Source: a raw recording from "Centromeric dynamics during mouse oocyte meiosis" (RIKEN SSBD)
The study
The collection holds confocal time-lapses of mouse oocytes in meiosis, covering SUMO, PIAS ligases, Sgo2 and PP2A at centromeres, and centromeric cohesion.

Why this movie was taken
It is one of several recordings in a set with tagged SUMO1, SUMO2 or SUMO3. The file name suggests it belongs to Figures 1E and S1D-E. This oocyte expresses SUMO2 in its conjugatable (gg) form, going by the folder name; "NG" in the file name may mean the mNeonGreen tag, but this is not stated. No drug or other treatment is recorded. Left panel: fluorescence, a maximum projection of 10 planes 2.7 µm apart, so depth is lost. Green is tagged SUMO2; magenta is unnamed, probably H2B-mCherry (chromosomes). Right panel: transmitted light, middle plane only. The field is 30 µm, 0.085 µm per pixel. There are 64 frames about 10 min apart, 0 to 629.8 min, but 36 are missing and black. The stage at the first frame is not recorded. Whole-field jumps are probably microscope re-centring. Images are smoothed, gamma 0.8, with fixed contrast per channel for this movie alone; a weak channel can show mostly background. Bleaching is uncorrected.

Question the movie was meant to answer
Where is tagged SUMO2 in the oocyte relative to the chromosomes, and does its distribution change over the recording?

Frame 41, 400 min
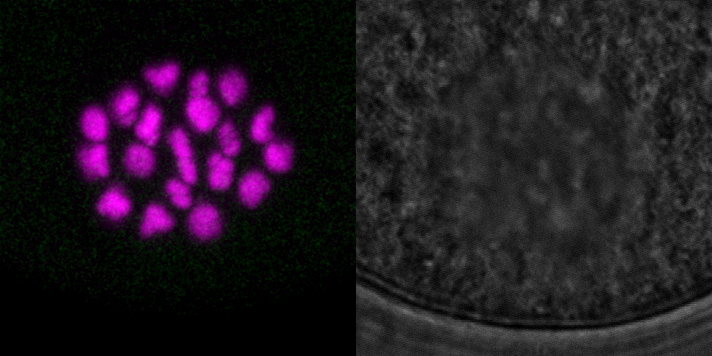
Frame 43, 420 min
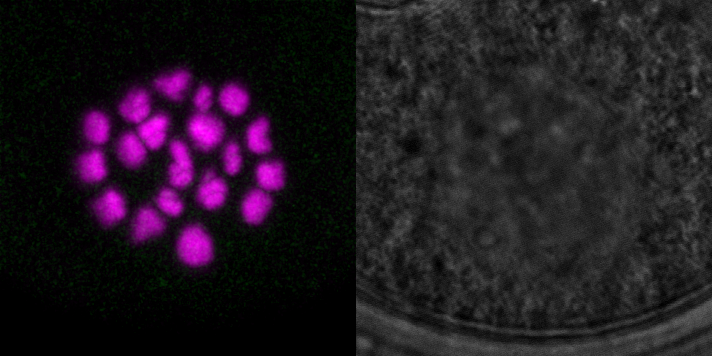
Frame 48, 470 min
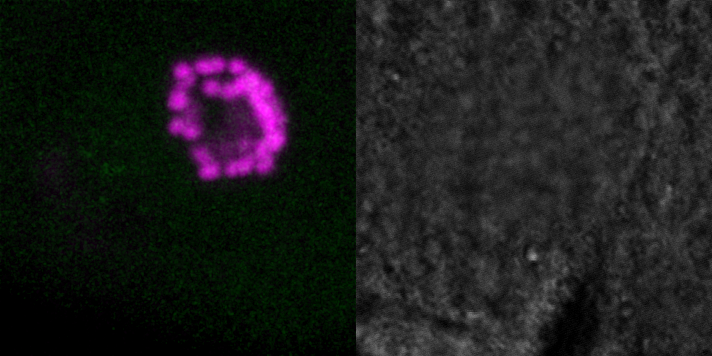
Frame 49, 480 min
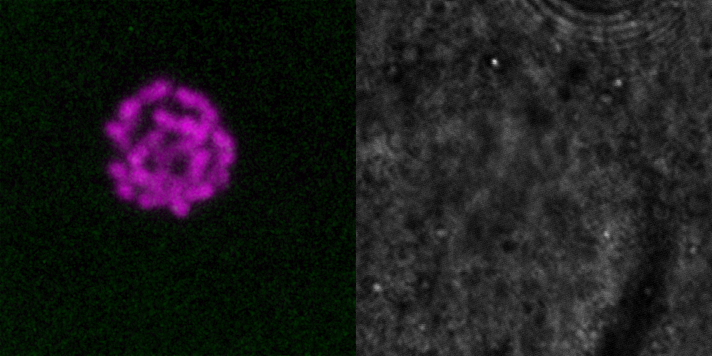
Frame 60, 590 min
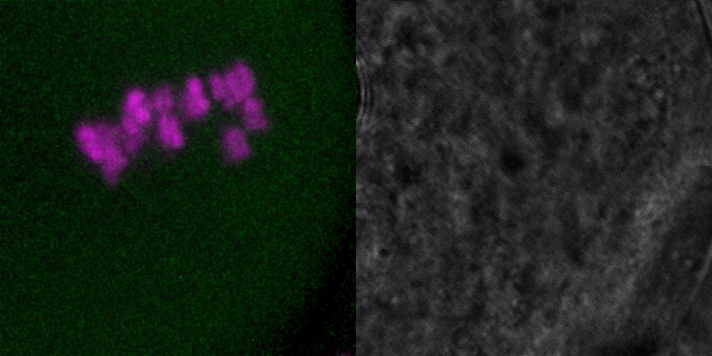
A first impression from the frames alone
SUMO2 returns to chromosomes in a short window between the two divisions. Seen: SUMO2 is clearly above its surroundings on the compact chromosome set at 470-480 min (and at 490 min in my notes), still on it at 520 min, and nearly gone at 540 min. It was at or near background on the bivalents from about 170 to 420 min and is absent again at 590-630 min. Known: CDK1 activity dips between meiosis I and II, and chromosomes stay condensed. Inference: the ligase/SENP balance on chromosomes probably flips briefly, perhaps marking proteins that must keep sister centromeres together. Compaction of the set could raise the apparent signal by overlap.

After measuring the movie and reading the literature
SUMO2 briefly marks egg chromosomes between two divisions
In 3 of 4 mouse eggs filmed with tagged SUMO2, the protein rose clearly on the chromosomes after they had been pulled apart and fell to near background as the second division set up; the fourth egg shows the rise but its fall cannot be measured, and the timing matches what the study's own title and later papers describe.

Between its two divisions the mouse oocyte must keep sister centromeres joined although separase has just acted. Here tagged SUMO2 is almost invisible on bivalents for most of meiosis I, rises on the chromosomes once they have segregated, and falls again as they spread for meiosis II.

What could not be tested comes first. There is no conjugation-dead SUMO2, no centromere marker, no stack and no inhibitor. The pixels show timed enrichment; conjugation, centromeric position and any role of CDK1, PIAS or SENP are not shown.

The enrichment is real. Against a local ring, chromosomes carry 0.2-1.5 units at 170-340 min, 9.5 at 470 min, 7.7 at 520 min, 2.3 at 540 min and 0.2 at 590 min. Three of four frames in the window exceed every shifted-mask value; frame 50 does not, although its fine structure follows H2B. It is a strong rise rather than a switch: 2.4-2.7 units, with a few foci, are present at 370-420 min.

Maximum projection could raise signal by stacking compact chromosomes, and it does inflate amplitude. But pixels of equal H2B brightness carry 4.3-7.9 units in the window against 1.3 on a crowded metaphase plate of the same cell, and in sibling L17 the set is already compact yet weak at frame 49, positive only at 53. Missing frames and wide planes limit the duration and could explain the dip at 480 min.

Among SUMO2 oocytes the rise after segregation is seen in 4 of 4, and rise plus fall in 3 of 4 (L14, L8, L17; L17 on one positive frame). In L16 one of two clipped sets passes and the fall lies within noise. One SUMO1 oocyte does not pass the equal-brightness test. The one SUMO3 oocyte opened was not seen to divide and gains signal on its bivalents. The claim therefore covers SUMO2 only.

It is probably not new. The dataset evidently belongs to Ding et al. 2018, which I could not open; its title names a post-anaphase SUMO pathway maintaining centromeric cohesion. The nearest paper opened, PMC12436617, states that SUMO and PIAS are required for pericentromeric cohesin after anaphase I. Immunostaining in PMC11496499 agrees at anaphase I but also reports SUMO-2/3 on chromosomes at MI and MII, which these movies barely show.

What might be left is the order of loss: in L8 the signal shrinks from the whole mass to foci. That is one oocyte, not reproduced by covered area in L14, and partly expected from fading and projection.

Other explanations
1. Overlap or compaction in the maximum projection. For: H2B brightness rises at compaction in L8 and L16, and equal-H2B selection cuts L8 from 13.3 to 8.6 and SUMO1 to near null. Against: equal-H2B pixels still differ 3-6 fold in L14 and 3-5 fold in L8 and L17; compact L17 frame 49 is weak. About 4% as sole cause; it inflates amplitudes.
2. Free SUMO2 retained around compact chromosomes, unconjugated. For: no conjugation-dead control; cytoplasmic haze rises late in L14, L8 and L16. Against: foci in L14 and L17, and in L14 the haze is highest (28-30) when chromosomes show nothing. About 8%.
3. Red bleed-through: bright H2B in meiosis I carries no green. Below 1%.
4. Depth, focus, bleaching or display: can cause the frame 49 dip; cannot easily cause the same order in 3 oocytes. About 2%.
5. Fall only apparent because haze rises: in L8 haze is flat (14-18) while signal falls from 13.3 to 1.2; in L17 haze barely changes between 53 and 56. For L14 haze rises from 13 to 19 between 53 and 55 while the difference falls 7.7 to 2.3. About 3%.

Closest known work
Ding et al. 2018 (no PMC copy found; not opened): same subject and stage, probably the same movies.
PMC12436617 (opened, passages) is the nearest paper opened on this stage: states that the SUMO pathway and PIAS are required for pericentromeric cohesin maintenance after anaphase I, targets unknown, citing Ding 2018. No SUMO imaging in the passages read.
PMC11496499 (opened) is the nearest opened localisation data: SUMO-2/3 immunostaining in mouse oocytes, on chromosomes at pre-MI, MI, AI and MII. Same at AI; differs because these live movies show little SUMO2 in MI and MII. Fixed, endogenous SUMO-2/3, no telophase series.
PMC8094117 (opened, passages): yeast Sgo1 SUMOylation; cites PIAS at oocyte centromeres.
PMC6679583 (opened, passages): C. elegans, SUMO peaks between chromosomes in early anaphase I; different place and organism.
Opened, no useful SUMO localisation result in the passages returned: PMC8013787, PMC12871464, PMC7617652.
Not opened: PMC4616058, PMC8629431, PMC5222697.
Left as new: at most the order of loss within the window, seen in one oocyte.

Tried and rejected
A wide median ring overstated frames 38-43 by including dim cell edges; replaced by a near ring. Whole-mask values for L16 mixed two clipped sets and were replaced by per-set values and nulls. The draft's claim of the same on/off in 4 of 4 SUMO2 oocytes was dropped: L16 fall is untestable. The draft's claim of a SUMO1 repeat was dropped after the equal-H2B test. The claim that both L16 sets carry SUMO2 was narrowed to one. Bright green bodies (L14 frame 50, L8, L16, L17) were masked; L8 frame 63 second set (20.4) is contaminated and unused. Shift nulls with 1-6 placements (L14 frame 43, L17 frames 40 and 46) are not used.

